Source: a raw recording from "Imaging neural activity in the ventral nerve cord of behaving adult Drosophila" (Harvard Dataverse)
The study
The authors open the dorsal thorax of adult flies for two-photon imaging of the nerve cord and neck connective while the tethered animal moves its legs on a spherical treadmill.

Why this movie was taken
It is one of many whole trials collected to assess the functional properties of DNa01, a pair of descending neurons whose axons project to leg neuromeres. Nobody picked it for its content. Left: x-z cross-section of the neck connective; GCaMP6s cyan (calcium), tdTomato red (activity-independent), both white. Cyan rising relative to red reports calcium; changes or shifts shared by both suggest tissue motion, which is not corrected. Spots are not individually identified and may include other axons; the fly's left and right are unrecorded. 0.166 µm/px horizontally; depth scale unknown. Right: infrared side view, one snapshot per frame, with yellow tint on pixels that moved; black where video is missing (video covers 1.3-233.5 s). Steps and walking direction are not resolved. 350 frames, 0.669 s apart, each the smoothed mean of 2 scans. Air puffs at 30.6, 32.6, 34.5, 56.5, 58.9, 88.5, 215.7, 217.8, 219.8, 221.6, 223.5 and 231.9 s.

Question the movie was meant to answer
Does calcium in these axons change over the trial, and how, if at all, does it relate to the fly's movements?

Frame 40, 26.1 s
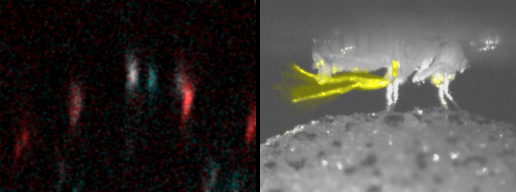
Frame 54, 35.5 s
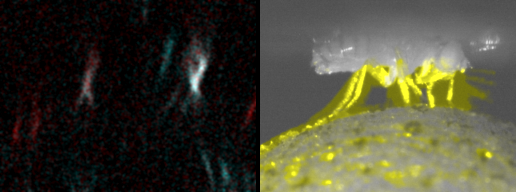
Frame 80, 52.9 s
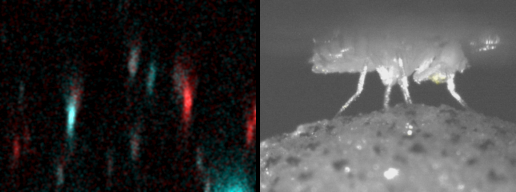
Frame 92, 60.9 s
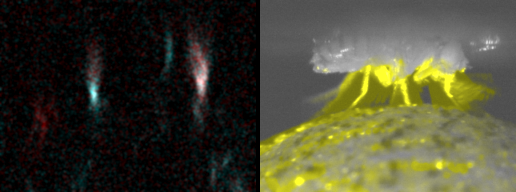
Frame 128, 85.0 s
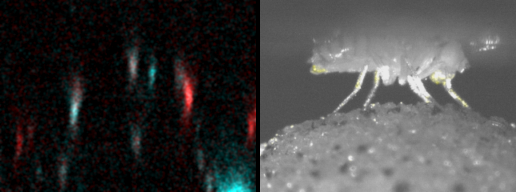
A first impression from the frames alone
The connective jumps to a recurring second position when the mouthparts move in an otherwise still fly. At 85.0 s the mouthparts carry the motion tint while the legs stand. The connective is displaced: a tdTomato-only profile appears at the far lateral edge, a small mixed profile appears beside the small GCaMP6s-rich axon, and the deep glow widens. At 86.3 s the leg posture is almost the same, the mouthpart tint is gone, and the edge and mixed profiles have left. A similar arrangement recurs at 26.1, 52.9, 173.3 and 213.4 s, each with tint at the mouthparts, but not at 198.7 or 200.0 s when they are still. This looks like repeated excursions to one preferred position, not random drift. The oesophagus runs through the neck near the connective (established anatomy), so proboscis, swallowing, crop or neck muscle action could push it (inference). It matters for the animal's mechanics and because it swaps axons in and out of the plane in a behaviour-locked way. Walking frames such as 72.9 and 113.1 s show a similar arrangement, so mouthpart motion is not shown to be the only cause.

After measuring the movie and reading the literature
Mouthpart movements shift one fly's neck nerve cord
In one tethered fly, each of the 23 frames in which the nerve bundle in the neck sat clearly deeper while the front legs were still was also a frame in which the mouthparts moved, and a second fly showed a weaker change in the image without a clear depth shift.

What could not be tested comes first. Nothing here shows that the mouthparts push the nerve bundle: that needs the proboscis held still, the neck muscles or oesophagus imaged, and timing finer than one frame. In the second fly the depth shift failed its test (p 0.14).

What is seen: in fly 1, when the front legs are still, the bundle of axons in the neck repeatedly shifts deeper and often sideways, a small mixed profile enters the section, and within a second or two it returns. Enlarged video shows that the tint beneath the head is the proboscis bulging out and being withdrawn. Of 71 such frames, 23 (17 runs) were displaced by 12 px or more, and 23 of 23 had mouth motion; but 15 of 38 mouth-motion frames were not displaced. Counting doubled and blurred frames as well, 32 of 38 mouth-motion frames were abnormal, against 0 of 32 with still mouthparts; six mouth-motion frames looked normal. No within-bout shift of the mouth trace in 5000 matched the real link, and a control patch showed none. The connective stayed at rest during hind-leg rubbing in frames 41-44. A less careful metric gave a weaker link with 11 still-mouth outliers, apparently drift. Thresholds were chosen after seeing the data.

Repeats: the second trial of this fly agrees (4 of 4 displaced frames; p 0.024). In a second fly a new profile and a misfit follow mouth motion, not depth. The third had no still frame with clear mouth motion and so tests little.

Trimmed: a single preferred position is not established, since three components fit as well as two; one of the five cited frames, 320, is a transition. Overshoot on retraction appears in only a few frames. The crop is excluded, because Methods remove it, and the head is glued. Front-leg movement shifts the connective the other way in this movie (median -24 px), so mouthparts are one mover among several.

Could the display make it? Averaging two scans explains doubled profiles and part of the misfit, not whole single-image offsets. A single x-z section cannot separate true depth change from obliquely running axons sliding along the neck. Red and green move together and the ratio of the two main axons is unchanged, so it is not calcium.

The source paper reports deformation generally. The nearest paper I opened, PMC10076225, reports frequent resting proboscis extensions and, separately, movement-related deformation. What is left as new is their frame-by-frame link, clear in one fly: a modest instance of known motion.

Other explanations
1) Neck-muscle or other internal contraction co-active with the proboscis, no direct push (about 30%). For: front-leg movement also displaces the connective. Against: no visible leg, abdomen or ball motion is needed. Untested.
2) Oesophagus stub or swallowing (about 10%): possible. Crop or proventriculus: excluded as written, because Methods say they, the salivary glands and aorta are removed.
3) Calcium change mimicking displacement (under 2%): red and green move together; GCaMP/tdTomato ratio of the two main axons is unchanged, 0.98x each, p 0.92 and 0.51.
4) Chance, drift or scanner jumps (about 3%): 0 of 5000 within-bout shifts; but drift did weaken the first metric.
5) Averaging: each frame is the mean of two scans, so doubled or blurred frames, and part of the misfit score, come from averaging a moving tissue. This cannot by itself make single, coherent offsets such as frames 40, 80, 128 and 260.

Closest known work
Nearest opened: PMC10076225 (Chen et al. 2023; passages read). Same: connective x-z sections in tethered flies, frequent spontaneous proboscis extensions at rest, and movement-related ROI translation and deformation. Differs: the passages read do not join extensions to connective displacement. PMC6197219 (opened): behaviour-related deformation, no proboscis link found. PMC9411199 (passages read): large inter-frame translations of the connective, no cause given in them. PMC9605690 (passages read): motion correction, no proboscis passage found. PMC7316511 and PMC5315463 (not opened): proboscis muscles and motor neurons. That proboscis movement shakes the brain in fly imaging is recalled from memory and my searches did not verify it. Left as new: only the frame-by-frame link of proboscis protraction to connective displacement, in one fly clearly.

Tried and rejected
Local template without registration: weaker, with 11 still-mouth outliers. Depth shift in fly 2: not significant. Fixed second position: not established. Overshoot on retraction: an earlier version of this report called it frequent; the counts support about 3 of 20 quiet frames, so I withdraw it as a general feature. False calcium change in the two main axons: none. Rhythm: some within-bout intervals are 4-6 frames, too few to claim. Profile windows were drawn from averages of displaced mouth-motion frames, so that test is partly circular. Walking frames overlap rest and displaced positions, so nothing is claimed for walking.

